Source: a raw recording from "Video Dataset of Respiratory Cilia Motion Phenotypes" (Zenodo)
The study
The authors filmed mouse trachea pieces under different temperatures, drugs and ACE2 manipulations with a high-speed video microscope, to build a benchmark collection for software that outlines ciliated areas and analyses ciliary beating.

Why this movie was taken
It is one of 14 control movies, each a different field, giving a reference for the treated samples. It shows a live tracheal explant from a BALB/c mouse (6-10 weeks) in L-15 medium with 10% serum, at 22 C, within 2 days of collection, with the ciliated edge seen from the side. The name probably means preparation 1, 22 C, field 3 (inferred). Grey is label-free DIC in one focal plane; there is no fluorescent marker. The field is 64 µm wide (0.0998 µm per pixel). There are 125 frames, 8 ms apart, from 0 to 0.992 s, timed from the stated 250 frames/s. No stimulus is recorded during the clip. Each frame averages two raw frames, which blurs very fast motion; camera stripes were subtracted and the image shrunk, with no registration. The clip is 1 s of a 6 s recording. Small motionless dark specks that recur across fields are probably dust in the optics. The direction of the larynx is unknown.

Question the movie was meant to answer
How, where and how often do cilia move along this untreated edge at room temperature?

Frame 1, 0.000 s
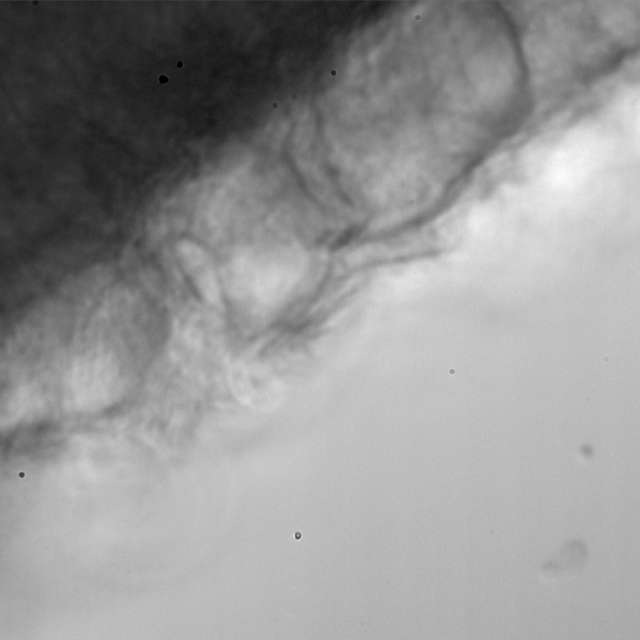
The tissue is the lining of a mouse trachea seen from the side, with its cells bordering the bright medium that replaces the airway lumen. In mouse trachea, multiciliated cells sit among secretory cells above basal cells. Each multiciliated cell carries a few hundred cilia several micrometres long, in which axonemal dyneins burn ATP to slide microtubule doublets. The sliding becomes a stiff, extended effective stroke and a bent recovery stroke, and neighbouring cilia coordinate to drive mucus toward the larynx. This untreated control asks where, how and how often they beat at 22 C, where dynein cycling should be slower than at body temperature.

The edge is uneven: rounded cells bulge into the lumen, the largest about 20 µm across with a smooth border over much of its face. They are probably secretory cells or cells swollen after dissection; without a marker, I cannot tell. Fine strands, most likely cilia, emerge around the recesses between bulges and lean along the neighbouring surface. The longest continuous strand probably combines several overlapping cilia, since it exceeds a typical single length. Less distinct fringes flank it. One frame captures posture only, so beating, stroke direction and frequency remain open.

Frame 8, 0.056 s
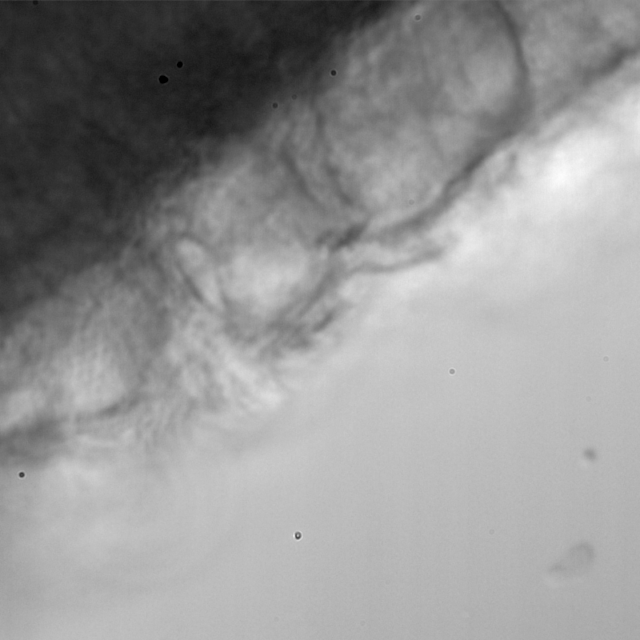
The cilia are active: within 56 ms the tuft on the small rounded cell changes shape while the cell bodies beneath hold still, so the bending comes from the axonemes rather than from tissue movement. At first its fine strands stretch along the cell toward the large neighbour. Over the next frames their far ends draw back toward the base, leaving a shorter, darker bundle. Bending or tilting out of focus would both look like this, and I can't yet call it effective or recovery stroke.

The longer strand sags and kinks near its root while its tip shifts little, suggesting that dynein-driven sliding is bending it locally. Paler cilia in the next recess also rearrange, from curled to straighter. Neither main group regains its starting posture, so if they are beating regularly, one cycle exceeds 56 ms (under about 18 Hz).

Two particles in the medium drift less than 1 µm in roughly the same direction, consistent with ciliary flow, though bulk drift could do the same.

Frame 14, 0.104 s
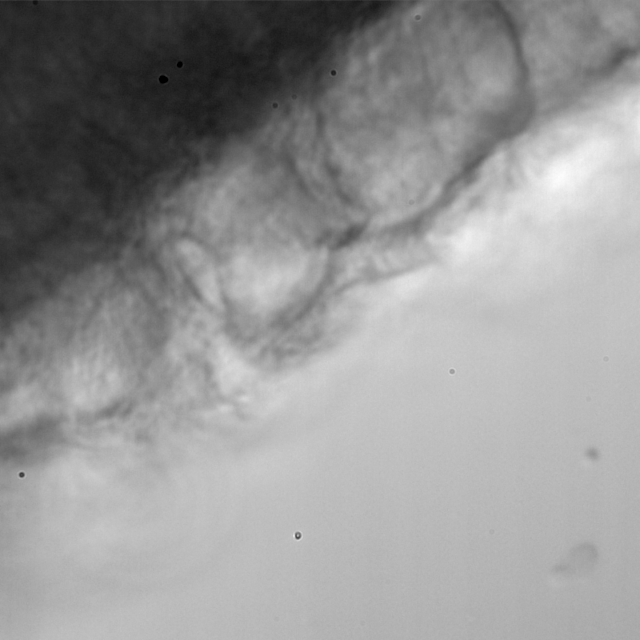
The cilia keep beating, and more of the edge proves to be ciliated. Fine crosswise strands appear between the long strand and the large cell and sharpen by 0.104 s. They span about 4 µm, a plausible cilium length, so the long strand may be the aligned tips or overlapping shafts of a row of bending cilia. Farther along the same cell, short fringes also become more distinct. This weakens my earlier suggestion that the large cell is secretory, although these cilia could belong to a neighbour at another depth.

The dark tuft on the small cell loosens into paler strands reaching toward the large cell again, partly reversing its earlier shortening, as expected if dynein activity switches sides of the axoneme. Meanwhile, cilia in the next recess draw away from the small cell, opening a gap, so the groups are probably at different phases. No full cycle is clear yet.

Particles creep on at roughly 5–10 µm/s in the same direction, and bulk drift remains possible.

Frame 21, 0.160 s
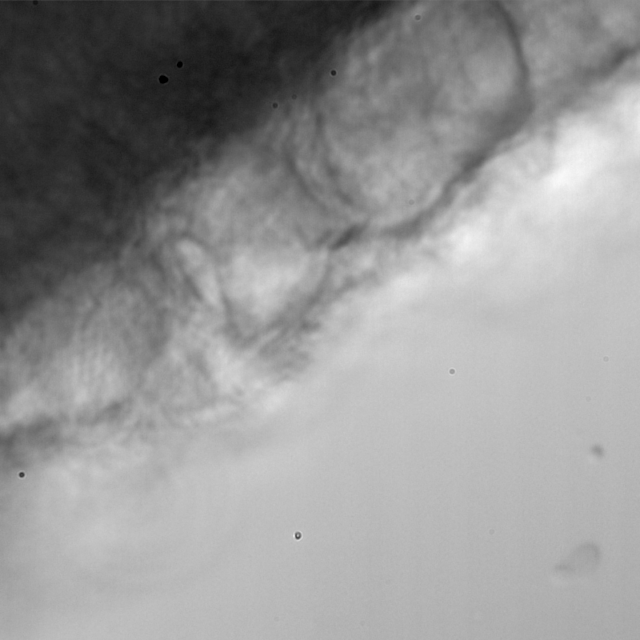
The long strand by the large cell comes apart, which supports reading it as many cilia lying in line rather than one structure. It shortens and fades by 0.128 s, a loop shows at 0.144 s, and by 0.160 s only short, uneven strands remain along the cell. Its cilia are probably bending out of alignment as dynein-driven sliding reaches different stages in each, though tilting out of focus would look similar.

The small cell's tuft gathers into a dark, curled bundle around 0.120–0.144 s, and its lumen-side strands shift about 6 µm toward the next recess at roughly 65 µm/s. It then fans into short, roughly parallel strands pointing into the lumen. It was also compact near 0.056 s, but in a different shape, and neither group has yet returned to an earlier posture. If they beat regularly, one cycle therefore exceeds about 160 ms (under about 6 Hz). In the next recess, cilia settle into a pale arch.

The cell bodies hold still. Both particles keep drifting from the small cell's side toward the large cell's, at about 4 and 11 µm/s, opposite to the tuft's shift, and I can't link that to one stroke.

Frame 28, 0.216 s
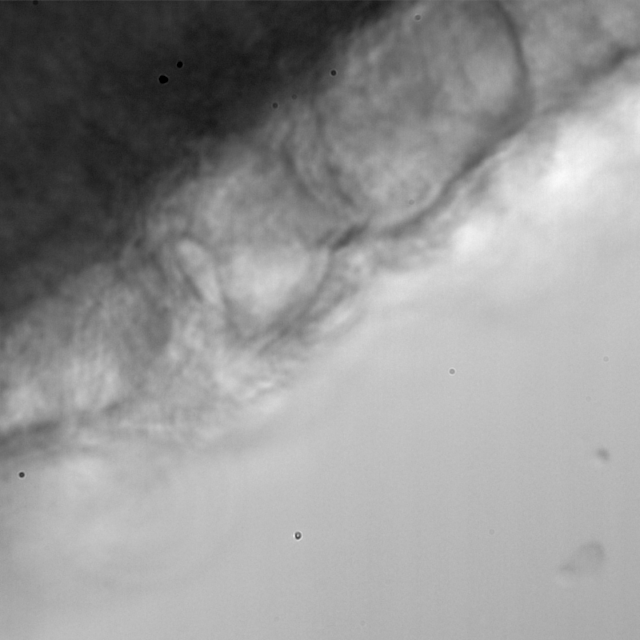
The small cell's cilia swing from pointing into the lumen to lying along the cell's face toward the large neighbour. Their dark fan persists through 0.168 s, flattens by 0.192 s and has become long, fine strands by 0.200–0.216 s. They were similarly stretched at the start, but the tuft as a whole does not yet match any earlier posture, so a cycle probably lasts 200 ms or more (about 5 Hz or slower). The extended swing runs opposite to the preceding shift toward the recess and could be the effective stroke. That is a guess: the particles do move toward the large cell's side, but they also drift away from the tissue, so they do not simply follow this swing.

By the large cell, a pointed strand extends near the recess by 0.176 s, then gives way to short fringes, and the long aligned strand remains absent. Its cilia are probably still at different stages of bending. In the next recess, the pale arch dissolves into fine strands, while the cell bodies stay put.

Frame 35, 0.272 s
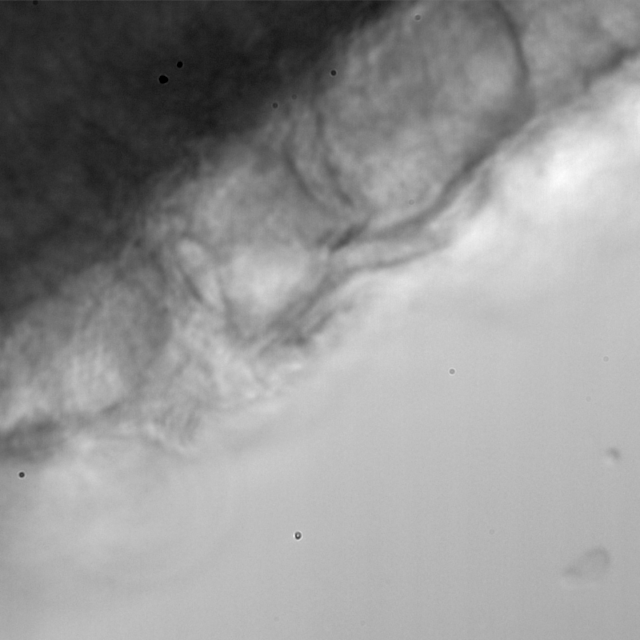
The cilia by the large cell line up again, so their long strand is a returning posture. A short strand standing a few micrometres off the cell sharpens by 0.240 s, lengthens toward the small cell by 0.256 s and joins its flank by 0.264 s. At roughly 15 µm, including the part along the flank, it is too long for one cilium, so it is probably the overlapping shafts or aligned tips of cilia in step. The group now closely resembles its posture near the start, about 255 ms earlier, which suggests a repeat near 4 Hz, or alignment on some beats only.

The small cell's cilia shorten from fine strands into a dark bundle that closely resembles the one near 0.05 s, about 225 ms earlier. Both groups may therefore keep a similar, slow rate. In the next recess, pale, curled cilia sharpen by 0.264–0.272 s, so its cilia are bending or coming into focus too. Both particles drift onward, the smaller faster (nearly 20 µm/s), suggesting flow varies locally.

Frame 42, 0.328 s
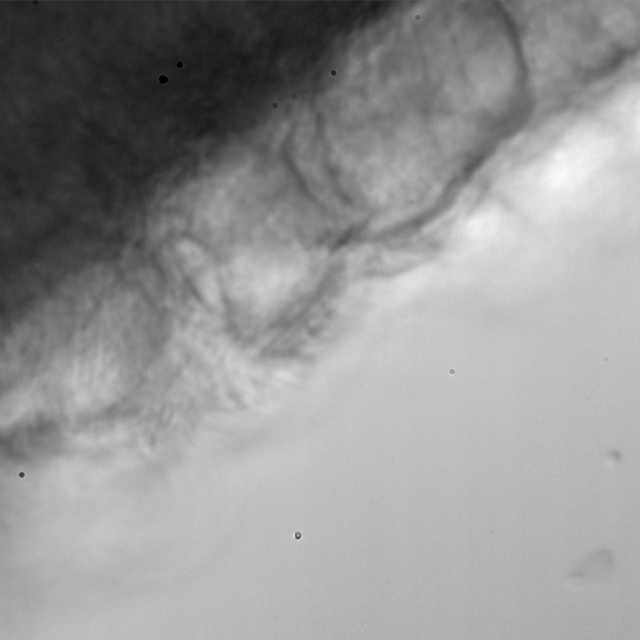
The cilia by the large cell go through the same sequence again. Their aligned strand holds from the small cell's flank until about 0.312 s, then pulls away from the flank, shortens and gives way by 0.320-0.328 s to fine crosswise strands reaching the cell surface. Similar strands appeared near 0.08-0.104 s, just before the first breakup, so a repeat of about 220-250 ms (near 4 Hz) gains support. The crosswise strands are probably individual shafts becoming visible as dynein-driven bending separates them, though alignment on only some beats could also explain the interval.

The small cell's dark bundle opens by 0.304 s into parallel strands and then a short, mottled fan. This only partly recalls its loosened tuft near 0.104 s, about 225 ms earlier, so its rate rests mainly on the returning bundle and still needs another phase. Cilia in the next recess lose their curled ends and fray into fine strands.

The larger particle now outpaces the smaller (roughly 9 versus 4 µm/s), so their earlier ranking was not a stable flow pattern.

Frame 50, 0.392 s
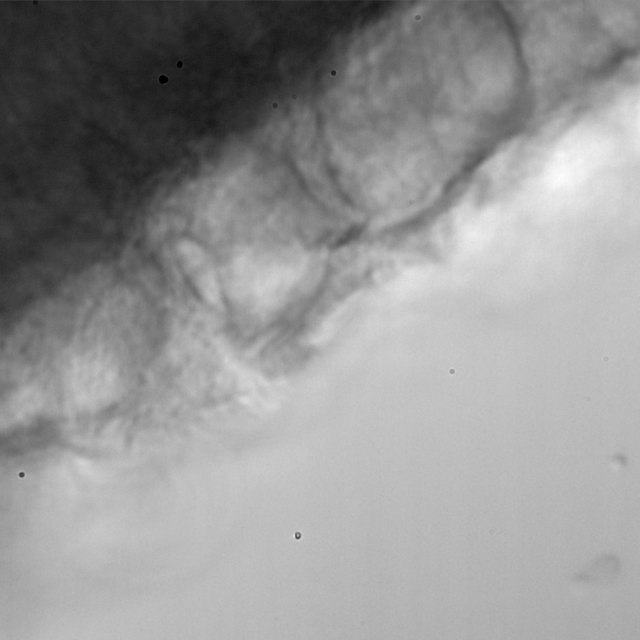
The cilia along the large cell move on through the sequence seen after the first breakup. Their remaining crosswise strands are drawn toward the small cell at about 50 µm/s and shorten into an uneven, pointed fringe by 0.360-0.368 s, and no long aligned strand re-forms. A similar fringe was present at 0.160-0.176 s, so the repeat near 4 Hz holds for a second phase, though alignment on only some beats still fits. Short dark tufts sharpen farther along the same cell by 0.384-0.392 s, so its ciliated border is probably wider than it first looked.

The small cell's lumen-side strands likewise shift toward the next recess, at roughly 40 µm/s. Much of the fan gathers into a blunt tuft pointing into the lumen, while a band nearer the large cell lies along the flank, separated by a gap at 0.392 s. The group resembles its fan of 0.160 s, about 230 ms earlier. On both cells the shift runs opposite to the particles: either the shafts swing that way, or a wave of bending passes along the rows. Cilia in the recess regain pale ends.

Both particles drift about 10-12 µm/s.

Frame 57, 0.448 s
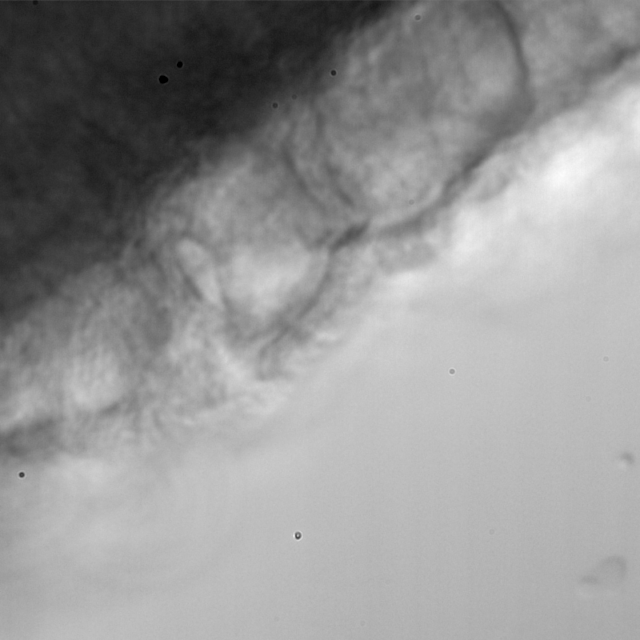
The small cell's cilia leave their bunched posture and spread back along the flank. The blunt tuft frays from 0.408 s and thins to a few curved strands by 0.432-0.448 s. The gap beside it narrows as fine, slanting shafts appear, until a loose fringe covers most of the flank facing the large cell. This partly resembles the flattening near 0.200 s, about 250 ms earlier, so the group's slow repeat extends to a third phase. Some strands still hook into the lumen, so dynein-driven bending probably remains out of step within the group.

By the large cell, the pointed fringe near the recess retracts into a compact, blunt patch by 0.440-0.448 s, while a tuft farther along opens into a band lying along the surface. The long aligned strand is still absent. A 220-250 ms repeat predicts its return around 0.46-0.52 s, which will test that interval.

Beyond the recess, a thin curved strand dissolves into short fringes. Both particles drift on at roughly 10-15 µm/s.

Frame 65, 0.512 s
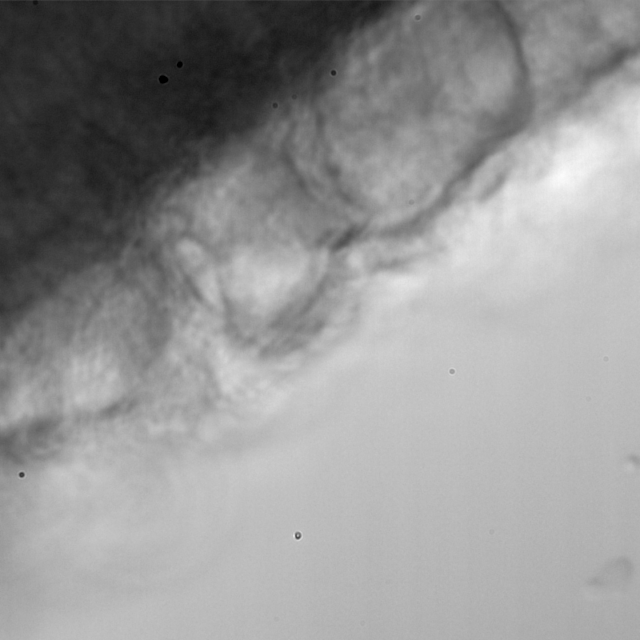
The cilia by the large cell begin to line up again, so the predicted return is at least partly met. Their blunt patch persists until about 0.488 s, then a thin strand sharpens along its lumen-facing margin by 0.504-0.512 s, standing a few micrometres off the cell. It spans only about 8 µm and still leaves a gap before the small cell's flank. A similar short strand appeared at 0.240 s, so the interval is about 260 ms (near 4 Hz). Shafts or tips are probably coming into step as dynein-driven bends coincide.

The small cell's hooked cilia straighten into slanting strands by 0.480 s, with a brief net swing toward the large cell around 0.488 s, much as happened near 0.22 s. They gather into a dark bundle along the flank by 0.504-0.512 s, about 240 ms after the bundle at 0.272 s. Both groups therefore probably repeat near 4 Hz.

Both particles continue at about 10-15 µm/s; the smaller is leaving the field.

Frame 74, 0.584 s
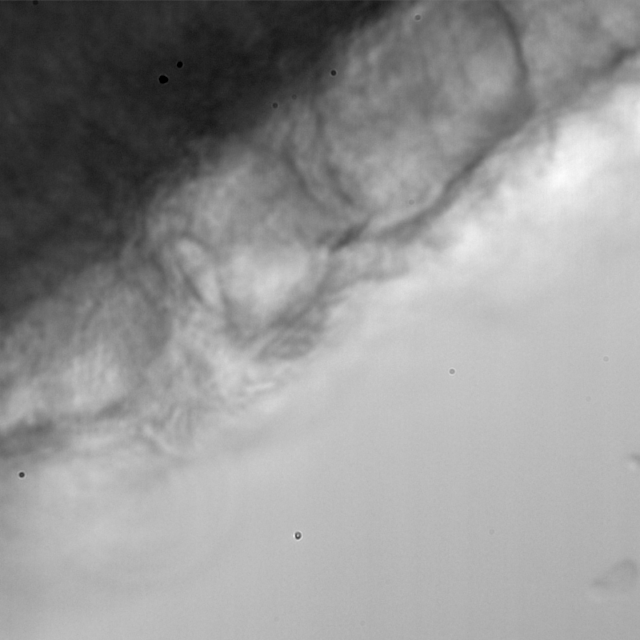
The cilia by the large cell complete the alignment that was starting, then break up again, so this looks like a repeating beat. Their strand extends to the small cell's flank by about 0.536-0.544 s, closing the gap. It then shortens by 0.576 s and fades by 0.584 s, as crosswise shafts reaching the cell surface stand out. Joining recurs about 275 ms after 0.264 s, and breakup about 250 ms after 0.328 s, giving close to 4 Hz. Dynein-driven bends probably bring neighbouring cilia into step, then carry them apart. Farther along this cell, a dark tuft loosens into a short, uneven fringe.

The small cell's bundle opens into strands by 0.544 s, then a mottled, looped tuft resembling those of about 0.328-0.352 s. This return after roughly 230-250 ms suggests that both groups share a rate near 4 Hz.

In the next recess, curled cilia sharpen from about 0.53 s, perhaps as they bend into focus. They last did so about 300 ms earlier, so this group may beat more slowly. The larger particle keeps drifting at about 7 µm/s.

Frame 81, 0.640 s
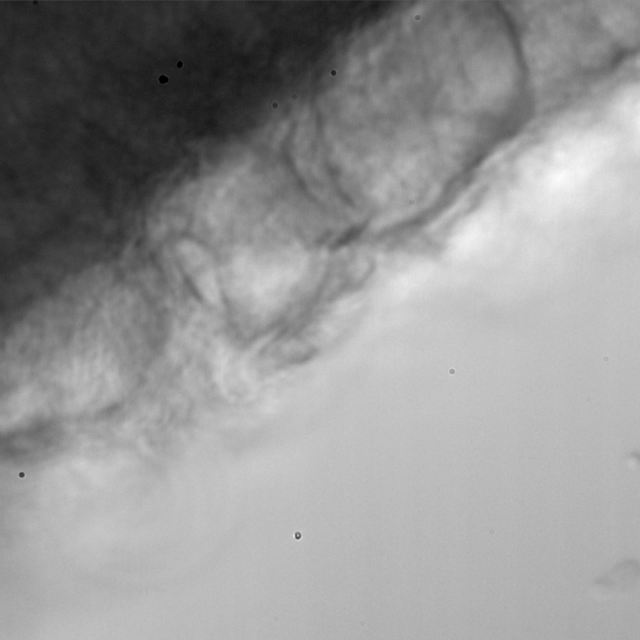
The cilia by the large cell pass into the next phase of their cycle, giving the roughly 4 Hz repeat another test. Their crosswise shafts and the remnant of the aligned strand draw back toward the small cell by 0.600-0.608 s. Along the large cell a pointed fringe then sharpens by 0.624-0.640 s, while slender strands lie along the surface beyond it. Similar pointed fringes appeared at 0.160 and about 0.364 s, so their spacing averages about 235 ms.

The small cell's mottled tuft thins and hooks at its tip, while a curl-ended band beside it reaches toward the large cell across a paler gap. This closely matches the divided tuft at 0.392 s, about 250 ms earlier. The tuft's lumen-side strands again shift toward the recess as this posture forms, so contrast keeps travelling in the same direction on both cells at this stage of the cycle.

In the next recess, the sharp curls shorten and fade by about 0.632 s, through bending or loss of focus. Cell bodies stay put, so axonemal bending remains the likely source of motion.

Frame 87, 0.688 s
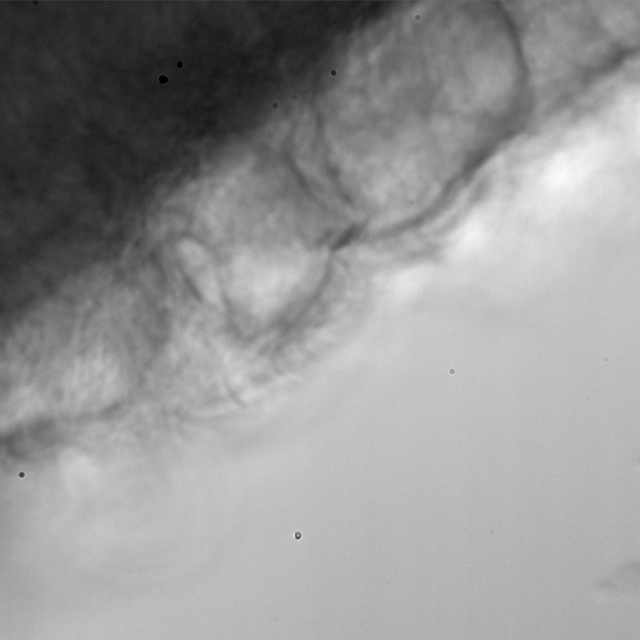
The small cell's cilia leave their divided, hooked posture and spread along the flank, the step that followed the similar posture at 0.392 s. The curl-ended band keeps its hook until about 0.656 s, then dissolves by 0.664-0.672 s, while the dark tuft nearer the lumen thins and frays. By 0.680-0.688 s a fringe of fine, short shafts fills the former gap. A loose fringe covered this flank at 0.448 s, about 240 ms earlier, so another phase supports a rate near 4 Hz. Dynein-driven bending is probably unrolling the curled shafts, although movement into focus could add to the effect.

The large cell's pointed fringe is sharpest around 0.664 s, then blunts and frays by 0.688 s, much as it did before 0.448 s, though less compactly. If the repeat holds, its cilia should start lining up again around 0.75 s.

In the next recess, straighter, fine strands replace the faded curls. The larger particle keeps drifting the same way.

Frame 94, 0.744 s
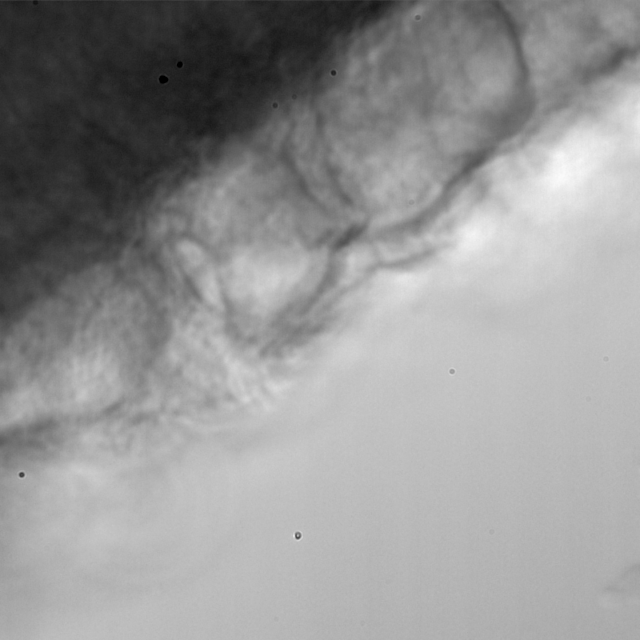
The cilia by the large cell realign on schedule, so the predicted return near 0.75 s is met. Crowded short strands give way to a thin strand that sharpens by 0.720-0.728 s and reaches the small cell's fringe by about 0.736-0.744 s. Onset comes roughly 220 ms after the last and 260 ms after the one before, averaging near 4 Hz with some variation between beats.

The small cell's loose fringe leans along the flank by 0.704 s, in a brief net swing toward the large cell that was also seen near 0.22 and 0.49 s; for most of each cycle its motion runs toward the recess instead. It gathers into a dark bundle by 0.736-0.744 s, about 235 ms after its counterpart near 0.51 s. The two groups therefore reach these postures together, as they did near 0.27 and 0.51 s. That recurring timing suggests they beat in step, perhaps coupled through the fluid between them, though two independent groups with similar rates could look alike over three cycles.

Beyond the recess, the neighbouring cell's dark tuft flattens into a band along its surface. The remaining particle drifts on at roughly 7 µm/s.

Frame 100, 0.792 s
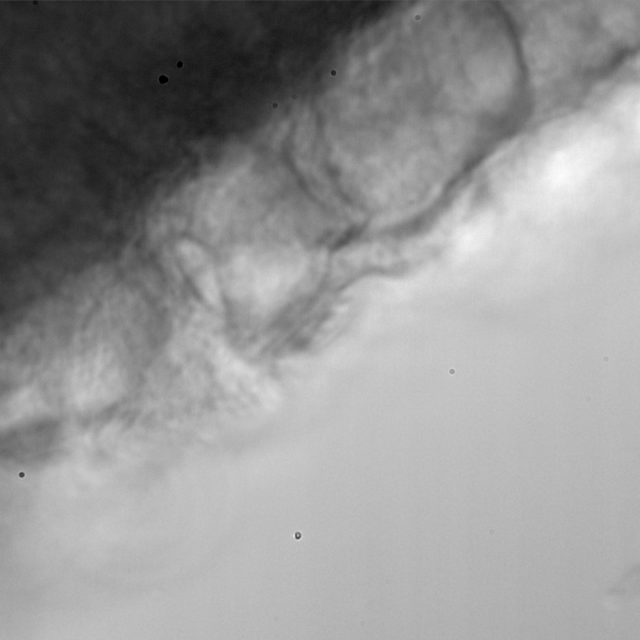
The cilia by the large cell reach full alignment and start to fall out of step, as they did after the two earlier joinings. Their strand runs unbroken into the small cell's flank by 0.752-0.760 s, about 220 ms after its counterpart, then arches and loses roughly 3 µm from its far end by 0.784-0.792 s while its near end stays connected. The far cilia are therefore probably leaving the shared posture first, as dynein-driven bends advance unevenly along the row, though tilting out of focus could also shorten the strand. Complete breakup near 0.83 s would fit the 4 Hz rhythm.

The small cell's bundle thickens, then opens by 0.784-0.792 s into parallel, slanting shafts with a ragged free margin, about 245 ms after a similar opening at 0.544 s. Both groups thus stay in step for another cycle. In the next recess, curved strands at the lumen margin fade, while beyond it the neighbour's flattened band thickens into a dark tuft by 0.776 s, probably cilia bunching.

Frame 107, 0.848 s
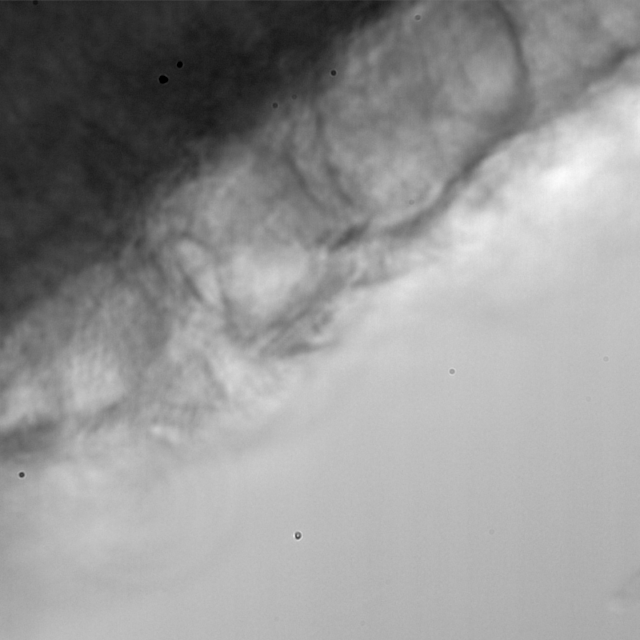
The cilia by the large cell fall out of step on about the expected schedule. Their strand pulls away from the small cell's flank by 0.816-0.832 s, then fades and shortens until crosswise shafts stand out at 0.848 s. Because the near end detaches while faint far strands persist to about 0.832 s, my suggestion that alignment is lost from the far end first does not hold. A short remnant survives at 0.848 s, so breakup runs slightly past 0.83 s, but the crosswise stage returns about 260 ms after 0.584 s, still near 4 Hz.

The small cell's slanting shafts loosen into a mottled, looped tuft with a dark strand reaching into the lumen, also about 260 ms after its counterpart. These two groups thus stay in step, through fluid coupling or merely similar dynein-driven rates. In the next recess a curl sharpens from about 0.832 s, roughly 300 ms after its last sharpening, which itself came about 300 ms after the one before. This group therefore probably keeps a slower rhythm, near 3.3 Hz, and does not share that of the other two. The large cell's farther tuft also loosens again.

